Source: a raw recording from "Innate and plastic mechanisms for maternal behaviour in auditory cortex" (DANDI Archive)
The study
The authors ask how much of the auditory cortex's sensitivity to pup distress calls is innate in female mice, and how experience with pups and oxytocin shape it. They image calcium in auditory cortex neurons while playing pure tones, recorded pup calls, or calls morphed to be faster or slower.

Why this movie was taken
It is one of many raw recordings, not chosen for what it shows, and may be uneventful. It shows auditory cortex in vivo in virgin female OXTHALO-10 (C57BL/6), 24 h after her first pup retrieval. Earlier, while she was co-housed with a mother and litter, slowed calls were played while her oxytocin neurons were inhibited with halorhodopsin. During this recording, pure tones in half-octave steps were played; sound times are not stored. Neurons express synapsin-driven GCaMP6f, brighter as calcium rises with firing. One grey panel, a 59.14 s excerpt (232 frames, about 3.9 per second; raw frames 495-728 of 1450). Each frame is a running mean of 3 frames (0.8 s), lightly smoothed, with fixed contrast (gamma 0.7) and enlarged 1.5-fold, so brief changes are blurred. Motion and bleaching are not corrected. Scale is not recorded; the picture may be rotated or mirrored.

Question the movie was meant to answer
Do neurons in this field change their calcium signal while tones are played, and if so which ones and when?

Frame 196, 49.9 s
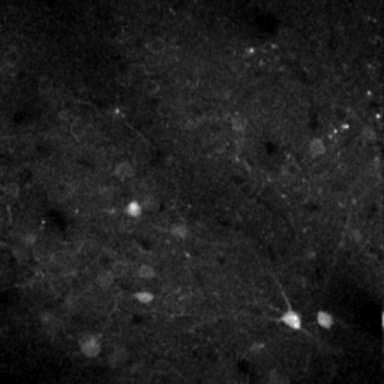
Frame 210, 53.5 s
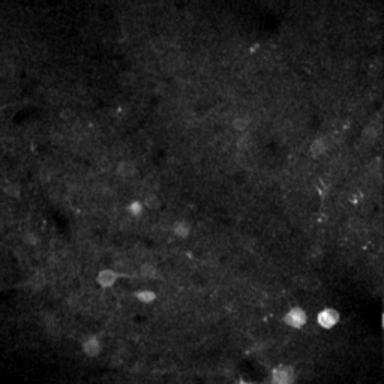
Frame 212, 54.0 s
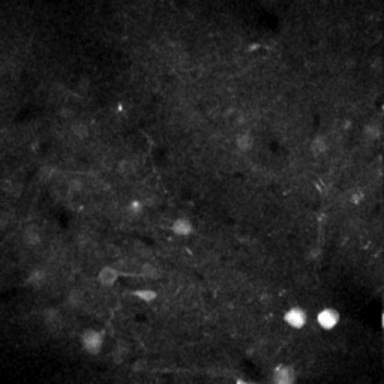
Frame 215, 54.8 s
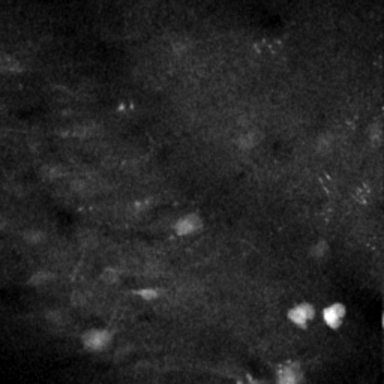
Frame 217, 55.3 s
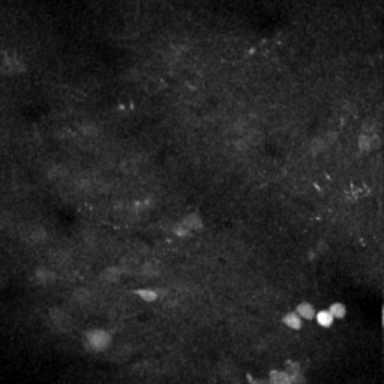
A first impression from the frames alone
Two separated neurons and a neurite brighten about half a second before the large brain displacement. Frames: the branched process lights by about 52 s. The partner and a previously faint, nucleus-sparing lower-left soma then rise together from about 52.7 to 53.2 s, before the clear displacement at 53.5 s. The lower-left soma shows no clear earlier event. Known: auditory cortex receives motor and arousal-related input, and locomotion suppresses tone responses. Inference: these cells may carry pre-movement or arousal drive, or a tone may have driven both the firing and a startle-like movement. This is a single coincidence, and 0.8 s averaging could place early axial motion before visible lateral motion.

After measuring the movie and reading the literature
Neurons lit before a jolt, likely by coincidence
In one mouse's hearing cortex two nerve cells really did light up about half a second before one large shift of the brain image, but sites in this field light up that close together just as often at other times, and 13 larger shifts in six movies were not preceded by extra activity overall.

Limits first. Sound times, behaviour video and a z-stack do not exist here, so no cause can be tested, and the source paper could not be read. There is one event. The count tests that could be run came out against a special link.

Seen. Near the end of the clip the image makes one large excursion. Just before it, a soma flat for more than 50 s brightens with its process, and the right-hand bright cell starts climbing. The soma goes from 1096 to 2380 raw units over frames 206-209, against an earlier maximum of 1213. Each displayed frame averages three, so I un-averaged the data: the soma steps at raw-equivalent frame 208, while the large displacement starts at about 210. The lead is about 0.5-0.77 s.

Could processing or focus have made it? Averaging shifts an onset by at most one frame. The excerpt leaves 12 other larger bouts for comparison, but not the rest of the 1450 raw frames. A single optical plane allows focus changes; against this, the image matches its reference well at 207-208, the motion template is at baseline, and earlier shifts never revealed this soma. One measurement points the other way: about 1 px of shift at frames 203-208 precedes and accompanies the rise. Such jitter occurs in 40% of windows, so I discount it without excluding it.

The branched process does not belong: it peaks at frame 203 and fires repeatedly elsewhere. Puncta the reader did not list do jump with the cells.

Counting. The four frames before this movement hold 3 onsets; 43% of comparable windows hold as many. Across 13 larger bouts in six movies there were 9 onsets against 12.11 expected (SD 4.15), and 0 of 13 bouts stood out. An earlier test gave 2.33 against 2.34 over nine bouts in this movie (p=0.52), but it could hide onsets close to movement, so a check replaces it. Against my reading: this mouse's three larger bouts total 8 onsets against 5.84 expected, two small bouts here had 8 onsets before them, and a signal of one extra onset per bout would have been missed.

Inferred. Chance overlap is likeliest (about 75%). A shared tone is possible, since tones trigger body twitches, but the published 67-100 ms whisking latency fits poorly (PMC13326863). That paper already describes movement-related activity here with tracked behaviour. What is left is narrow: in this one event the two cells' brightening probably was not made by the displacement that followed.

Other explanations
1. A tone drove the cells and also triggered a twitch or arousal movement (about 12%). For: tones were playing, and tones trigger whisking with body twitches (PMC13326863). Against: reported whisking latency is 67-100 ms, shorter than 0.5-0.77 s, although a larger later movement is possible. Test needed: sound times; not stored, cannot be run.
2. Pre-movement, corollary or arousal drive (about 7%). For: the cells lead the visible displacement; the same mouse's 3 larger bouts total 8 onsets against 5.84 expected. Against: 1 event, 0 of 13 bouts above chance at P<0.05, and the partner's rise at about frame 160 had no large displacement. Test needed: treadmill or face video and all 1450 raw frames; not available.
3. Early axial motion bringing cells into focus, or a response to a small movement that began earlier (about 4%). For: about 1 px of shift at frames 203-208. Against: that jitter is common (40% of windows), correlation is high at 207-208, and earlier larger shifts did not reveal the rimmed soma. Test needed: z-stack or structural dye; not available.
4. Smearing by the 3-frame running mean (about 2%). It can displace an onset by at most one frame; the lead of 2-3 frames is what remains after un-averaging.

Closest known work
PMC13326863 (opened in passages) is the nearest. Same: two-photon calcium imaging of mouse auditory cortex with pure tones; a subset of neurons modulated around brief whisker and whole-body twitches; tones trigger such twitches. Differs: tracked behaviour, thousands of events, responses scored 0-1.5 s after whisking. Left as new here: only a lead of about 0.5-0.77 s before image displacement in one event, which is within chance.
PMC10499203 (opened; no passage matched my pre-movement words; abstract): ensembles encode sound and locomotion speed.
PMC9905016 (abstract only): sound-evoked activity in visual cortex predicted by small body movements.
PMC7318612 (abstract only): z-motion artefacts in awake imaging.
PMC8387235 (opened in passages): cites the source paper; the passages read show no movement-locked auditory cortex imaging.

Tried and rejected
Axial-focus artefact: made unlikely by reference correlation, motion template and control cells, not excluded without a z-stack. Running-mean smear: un-averaging with synthetic controls. Excess activity before movement: three counts, none showing a consistent excess. The first two could miss onsets close to movement; the third fixes that. Isolated high counts are kept on record: other3 frame 214 had 4 against 1.18, main frames 33 and 111 had 8 each. Tone times from onset rhythm: many periods scanned, best periods disagree (2.6 s and 3.35 s), no conclusion. Same cells in the same mouse's other two movies: different field.

